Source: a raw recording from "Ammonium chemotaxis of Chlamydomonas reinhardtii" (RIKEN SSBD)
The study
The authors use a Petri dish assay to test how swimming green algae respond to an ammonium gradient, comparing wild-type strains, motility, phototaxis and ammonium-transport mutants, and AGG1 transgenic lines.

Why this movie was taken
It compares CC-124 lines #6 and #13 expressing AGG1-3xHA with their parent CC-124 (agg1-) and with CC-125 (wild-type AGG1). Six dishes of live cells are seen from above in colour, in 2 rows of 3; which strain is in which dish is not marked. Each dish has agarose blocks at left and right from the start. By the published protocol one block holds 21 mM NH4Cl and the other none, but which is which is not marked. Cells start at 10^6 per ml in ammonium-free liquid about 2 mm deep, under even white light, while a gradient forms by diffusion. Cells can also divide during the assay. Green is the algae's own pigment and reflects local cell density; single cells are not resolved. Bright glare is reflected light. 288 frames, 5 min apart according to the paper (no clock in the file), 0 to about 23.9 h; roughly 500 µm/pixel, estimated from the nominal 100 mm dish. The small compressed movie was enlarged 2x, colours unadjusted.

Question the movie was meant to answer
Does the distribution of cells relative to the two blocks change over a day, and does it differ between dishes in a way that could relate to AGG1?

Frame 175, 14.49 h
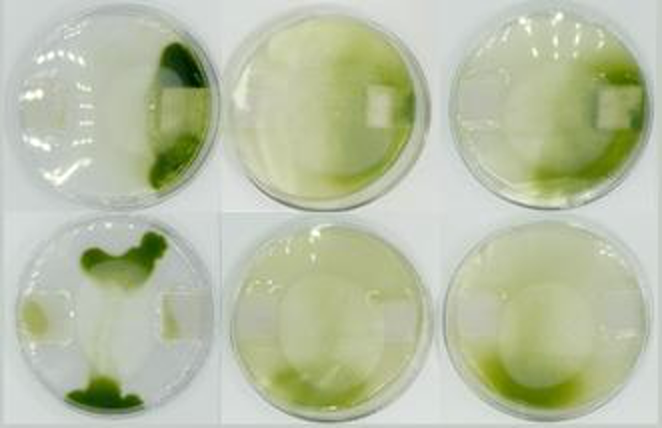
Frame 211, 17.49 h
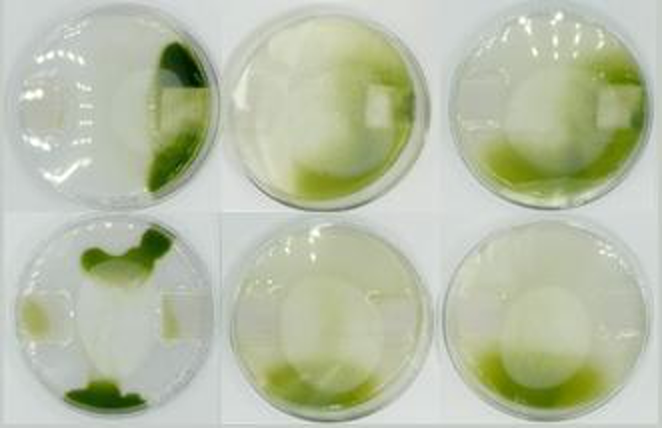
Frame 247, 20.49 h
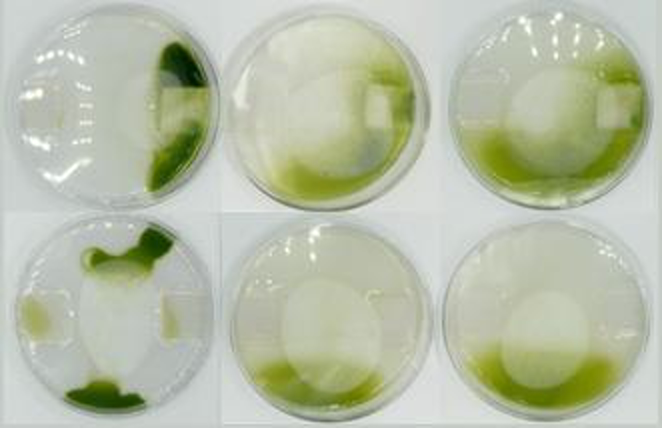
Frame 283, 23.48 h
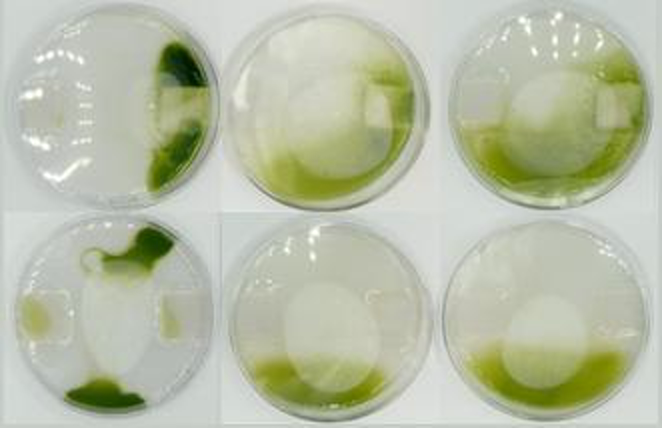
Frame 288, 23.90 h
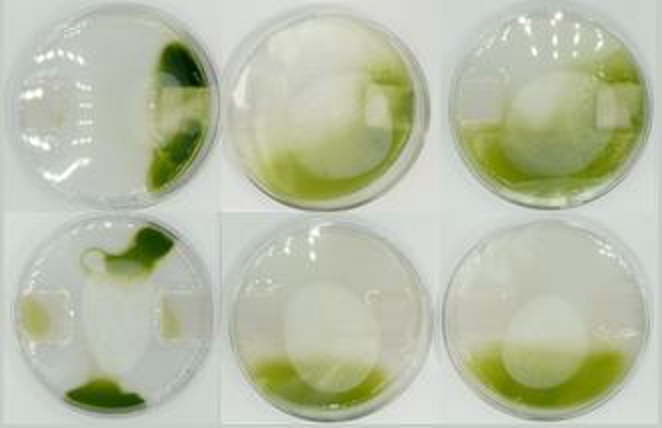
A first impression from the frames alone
A dense lobe empties from inside while its outline stays in place. Seen: the lobe's interior clears progressively from about 18.5-19 h, leaving a thin closed rim that keeps the lobe's former shape for about 5 h, next to a mass that stays dense. A simple shrinking or dispersing swarm should lose its edge too. Inference: edge cells may have adhered, secreted matrix or lost flagella, while interior cells swam or flowed into the neighbouring mass. Alternatives are an edge held by circulating flow, or interior cells bleaching or dying in place.

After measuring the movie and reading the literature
One departing algal lobe left a fading outline
In one dish, a dense patch of green algae cleared from one side over about five hours and left a thin green line along its old edge that slowly faded; what holds the line there is unknown.

What cannot be known here comes first. Single cells are not resolved, so whether rim cells are attached, embedded or swimming, and whether interior cells left or died, is untested. The one transfer test available gave a weak answer: from frame 222 to 286 the lobe lost 332 density units and the rest of the mass gained 131, about 40%, while the total fell 10%. The dense arm is almost black, so its gain may be undercounted.

What is seen is firm for this one lobe. In the lower left dish, two early lobes fuse by about 8 h. The right side grows towards the dish wall; the left lobe stays put, its outer edge within half a pixel from frame 108 to 192, and thins from about 12.5 h. At about 18 h density collapses just inside the left edge and a clearing front sweeps right at about 0.5 um/s, reaching x=104 by frame 285. The interior falls to 1-2% of its former density; the old edge keeps about 14% and its outer skirt about 30%.

The first reader was right in substance, with three corrections: the lobe drains from one side, not from its middle; the rim is an arc, weak below; and it fades, with a time constant near 2 h towards a low plateau. The rim is in 29 of 29 unaveraged frames, noise is independent between frames, and drift is small, so compression or averaging did not make it.

It is not general. Among 10 vacated patches or edges viewed, one left a clear rim, two a faint outline, one an ambiguous patch and six nothing, including the underside of the same mass. Some lay in green surroundings where a faint rim could hide.

The favoured inference is that most cells rejoin the swarm moving right, at a speed near the authors' 0.6-1.2 um/s, while a minority at the long-stationary perimeter is held back for hours. Swimmers held by a lingering chemical or flow boundary, and death or bleaching of some cells, remain open.

The source paper (PMC10319813) describes collective migration and suggests cilia adhesion, but the text reports no rim; its Fig. 5 could not be viewed. Light-dependent flagellar adhesion is known. What is left as new is the fading outline itself. Strains are unmarked, so nothing follows about AGG1. A gentle rinse and microscopy of such a rim would decide.

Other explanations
1. Swimmers held at an old edge by a chemical, light or flow boundary (about 25%). For: smooth decay, slight inward drift, most retreats leave nothing. Against: the rim stays as the mass recedes >20 px.
2. Bleaching or death in place as the main cause of clearing (about 15%). For: total OD falls 10% and 60% of the loss is unaccounted. Against: a travelling front, interior still yellow-green while thinning (R,G,B 175,184,133 at f260), clear liquid behind. Not excluded.
3. Drying, dewetting or a lid effect (about 10%). For: a pale central oval also develops in other dishes and in the cell-free dye dish. Against: residue at the original boundary and not at the moving front; cleared area close to nearby clear liquid; rim lies beyond the oval's edge.
4. Compression ghost, sharpening halo or averaging (about 2%): frame noise is uncorrelated, decay is gradual, and the rim is in 29 of 29 unaveraged frames.

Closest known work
Nearest: PMC10319813 (opened, source). Same: assay, dense aggregates that form and migrate collectively, adhesion suggested. Left as new: the one-sided clearing front in a lobe and the fading outline at its former edge.
PMC8633776 (opened, passages): dense C. reinhardtii aggregates form reversibly in low light through self-generated oxygen gradients; cells adhere to surfaces at short wavelengths. Differs: thin chambers, low red light; no rim in the passages read.
PMC7759384 (opened, passages): flagellar adhesion force, stronger in blue than red light. A candidate mechanism; single cells, no pattern.
PMC11621555 (opened, word search): chemotaxis steering follow-up; nothing on aggregate outlines.
PMC4823988 (not opened, abstract only): vortical ring of Chlamydomonas with a bubble plume; flow, not residue.

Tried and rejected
Codec ghosting: frame-noise lag correlation and key-frame periodicity, none found. Averaging: rim present in 29 of 29 single frames. Camera drift <=0.35 px. First regional mass balance had overlapping boxes, replaced by non-overlapping masks. First radial script failed on array shapes, redone. Colour ratio of the rim dropped as evidence, baseline-sensitive. Generality of outlines rejected: 6 of 10 cases had none. Searches for residual-rim swarms found nothing relevant.

